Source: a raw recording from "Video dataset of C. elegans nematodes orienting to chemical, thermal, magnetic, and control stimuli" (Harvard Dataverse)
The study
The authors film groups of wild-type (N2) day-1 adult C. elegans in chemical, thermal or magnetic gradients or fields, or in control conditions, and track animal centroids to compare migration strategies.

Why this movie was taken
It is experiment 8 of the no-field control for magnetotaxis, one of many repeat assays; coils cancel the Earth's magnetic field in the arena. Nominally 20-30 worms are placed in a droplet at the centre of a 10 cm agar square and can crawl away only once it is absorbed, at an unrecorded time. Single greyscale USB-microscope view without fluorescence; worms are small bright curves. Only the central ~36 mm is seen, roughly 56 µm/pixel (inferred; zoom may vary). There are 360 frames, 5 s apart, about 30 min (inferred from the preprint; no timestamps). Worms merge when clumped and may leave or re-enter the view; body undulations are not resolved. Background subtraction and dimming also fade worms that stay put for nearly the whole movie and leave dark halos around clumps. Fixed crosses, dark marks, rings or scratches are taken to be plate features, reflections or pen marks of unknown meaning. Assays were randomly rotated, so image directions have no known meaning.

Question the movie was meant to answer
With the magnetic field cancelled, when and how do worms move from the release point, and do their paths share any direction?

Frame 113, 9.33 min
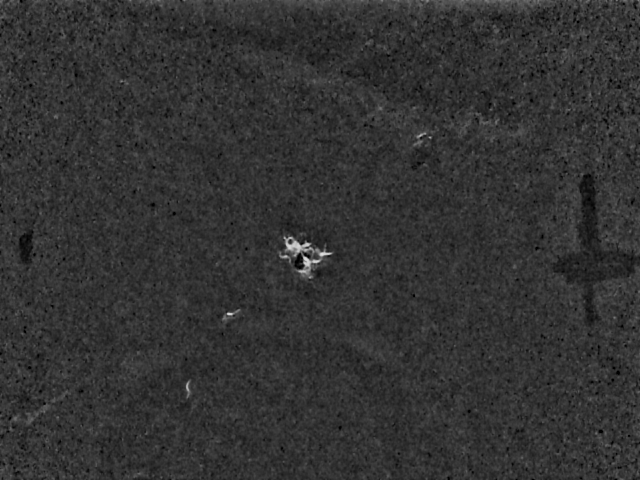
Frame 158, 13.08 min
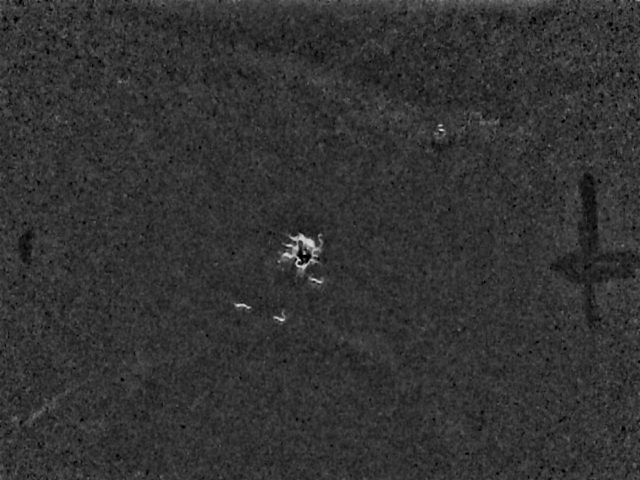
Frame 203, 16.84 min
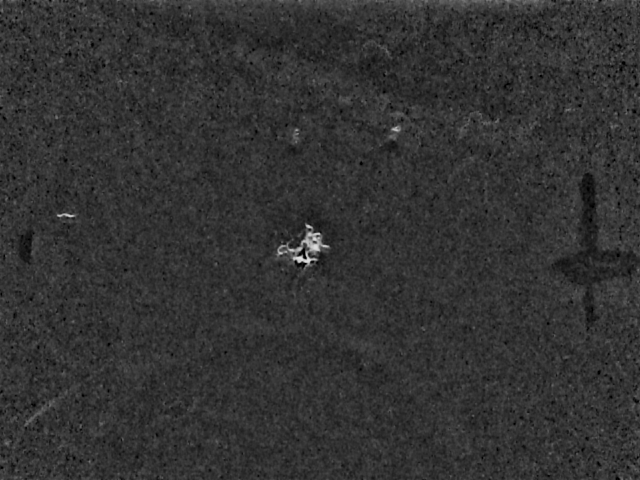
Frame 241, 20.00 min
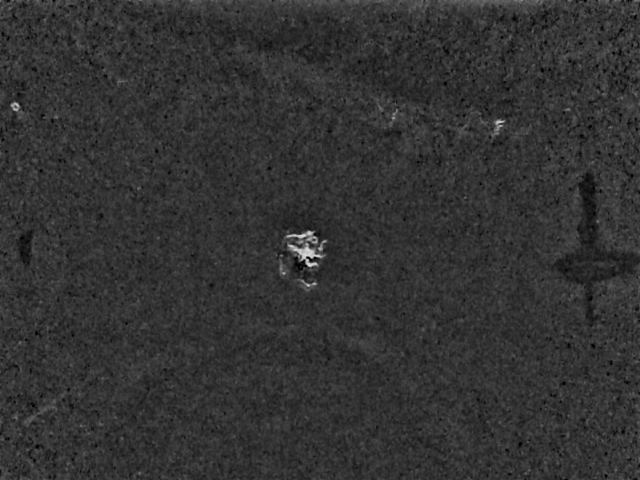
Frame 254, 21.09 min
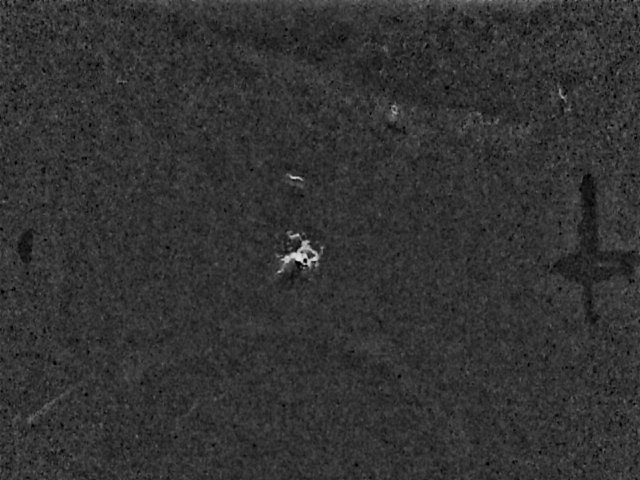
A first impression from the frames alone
Free worms repeatedly linger on or beside a faint band, which may explain the one-sided occupancy. Seen: the band is present from the first frame. One slow worm stays on or very near it in the sampled frames from about 17.9 to 21.3 min. A second is near it at about 19.6-20.0 min and again at 23.0-24.75 min, and others pause close by at about 9.3 and 12.75-13.1 min. The notes record a lingering bias to one half of the plate but do not link it to this feature. Inference: if the band is a real groove, ridge, scratch or moisture line, it could trap crawling worms or make them turn, giving a plate cue in a supposed no-cue control. It could instead be only a reflection, and worms also lingered away from it earlier (about 3-5 min, opposite side).

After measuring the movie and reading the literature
Two worms loitered beside a faint plate mark
On one plate, two tracked worms, mostly one of them, spent more time and made less headway on a faint fixed streak than elsewhere, but two animals and a streak picked after the fact cannot show that the streak holds worms.

A worm crawling on bare agar alternates runs with bouts of reversing and looping, so some place on every plate will hold it for minutes. The question is whether a faint diagonal streak in this no-field control holds worms because of something about the streak. The tests that would decide it, new worms on the same plate or oblique light on the agar, cannot be run from this recording.

The streak is a real, static feature. Its contrast stayed the same for 30 minutes, including when the ring reflection disappeared, and it is absent from five of five other movies. Whether it lies on the agar or on the plastic cannot be decided.

The dwells are real, but belong to fewer animals than they seemed to. The pauses at 9.3, 12.8-13.1 and 17.9-21.3 min are one worm, and the later ones a second. These two supply all 126 linked worm-frames within 12 px. In single frames the first worm coils in place there. Both advanced about half as far per 30 s on the streak as off it. Rotating whole paths about the release point gives p=0.037 and 0.025, and 0.013 together. Only 1 of 75 virtual streaks placed clear of the real one was as slow, and the first worm's occupancy peaks at the ridge. These measurements speak for a local effect. They remain a hint: the streak was picked because worms were seen there, and the sample is two.

Other measurements speak against a trap. Of 17 pauses of a minute or more, 13 were away from the streak. The worms turned back there no more often than at virtual streaks (11 turn-backs, 8 crossings). Without its longest pause the first worm's slowing is unclear (p=0.14), and it did not travel along the streak. A third worm merged with the first there, made a short back-and-forth and left within about half a minute. Scratches on other plates drew no excess, though they may be a different kind of mark. The streak does not explain the lopsided occupancy: without it, the upper half still holds 555 worm-frames against 300.

Ordinary local search therefore remains somewhat more likely than a surface irregularity, and the cause is untested. Spontaneous changes in reorientation off food are published (PMC12310198), as are reversals at real agar edges (PMC8356024). The nearest paper ran worms in turn on one plate to exclude plate cues for direction (PMC3818405), and that design is the control needed here. The source preprint could not be read; the dataset record does not mention the feature.

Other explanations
1. Physical agar feature (ridge, groove, thickness edge, moisture line) that slows worms, about 33%. For: sharp occupancy peak, slow progress in both worms and in only 1 of 75 disjoint virtual bands. Against: 8 crossings, and turn-back fraction no higher than elsewhere; C made a short back-and-forth and left by frame 227 (its identity through the merge with A at frame 221 is inferred); scratches on two other plates drew no excess (13 detections vs 18-58 on rotated copies; 3 vs 0-44), though these are different marks and may lie on the plastic.
2. Worm contact or trail cue, about 6%: A revisits its own ground and C merged with A there once. Untested.
3. Processing or detection artefact, about 1%. The frames are background-subtracted and static signal is dimmed by 70%; this could exaggerate or sharpen the band's look, and dims still worms, but would not create moving, curling worms seen in single frames. Local noise there is 4.1 vs 3.3. Maximum projections were used only for display; counts come from single-frame detections.
4. The band as the reason for one-sided occupancy: not supported. Upper half 681 worm-frames, lower 300; without band frames still 555 vs 300. A was in the upper half, off the band, from frame 46.

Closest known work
Nearest, opened: PMC3818405 (passages). Single adults off food on large agar plates; animals run one after another on the same plate showed no correlated path direction. Same concern (a hidden plate cue in a no-cue assay); differs in testing direction, not dwelling at a visible mark. What would be left as new is only residence at one faint mark, which two worms cannot establish.
PMC12310198 (passages): off-food worms vary stochastically between high and low reorientation; supports unprompted dwelling. No plate mark.
PMC8356024 (opened): N2 reverse at cut agar edges, reduced in mec-3; an edge, not a streak.
PMC2430527 (opened): agar posts alter speed through mechanosensation; engineered, in liquid.
PMC13518797 (passages): touch neurons sense substrate mechanics; no single mark.
PMC4358340 (abstract only): local-to-global search.
PMC5898907 (passages): same group's magnetotaxis dispute; the passages read do not deal with plate marks.

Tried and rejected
Band as the ring reflection: rejected. Band common to all plates: absent in 5 of 5. Guide rail: rejected for A; B suggestive, n=16. Extra turning back at the band: not found. Cause of one-sided occupancy: not supported. General slowing with distance from release: no consistent trend, though this movie is slowest at 140-180 px (14.8 vs 19-23 px elsewhere). First scratch test in CURRENTCTRL_8 failed because the tracker lost fast worms; repeated with unlinked detections. NOFIELD_9, one of 2 scratch movies in a check, had 48 on scratch vs 6-74 rotated, no excess, and moved faster there (35.3 vs 12.6). Early tracks on the fading ring were removed. First virtual-band speed null (48%) was flawed by possible overlap and was replaced by a check, which went against my first reading.

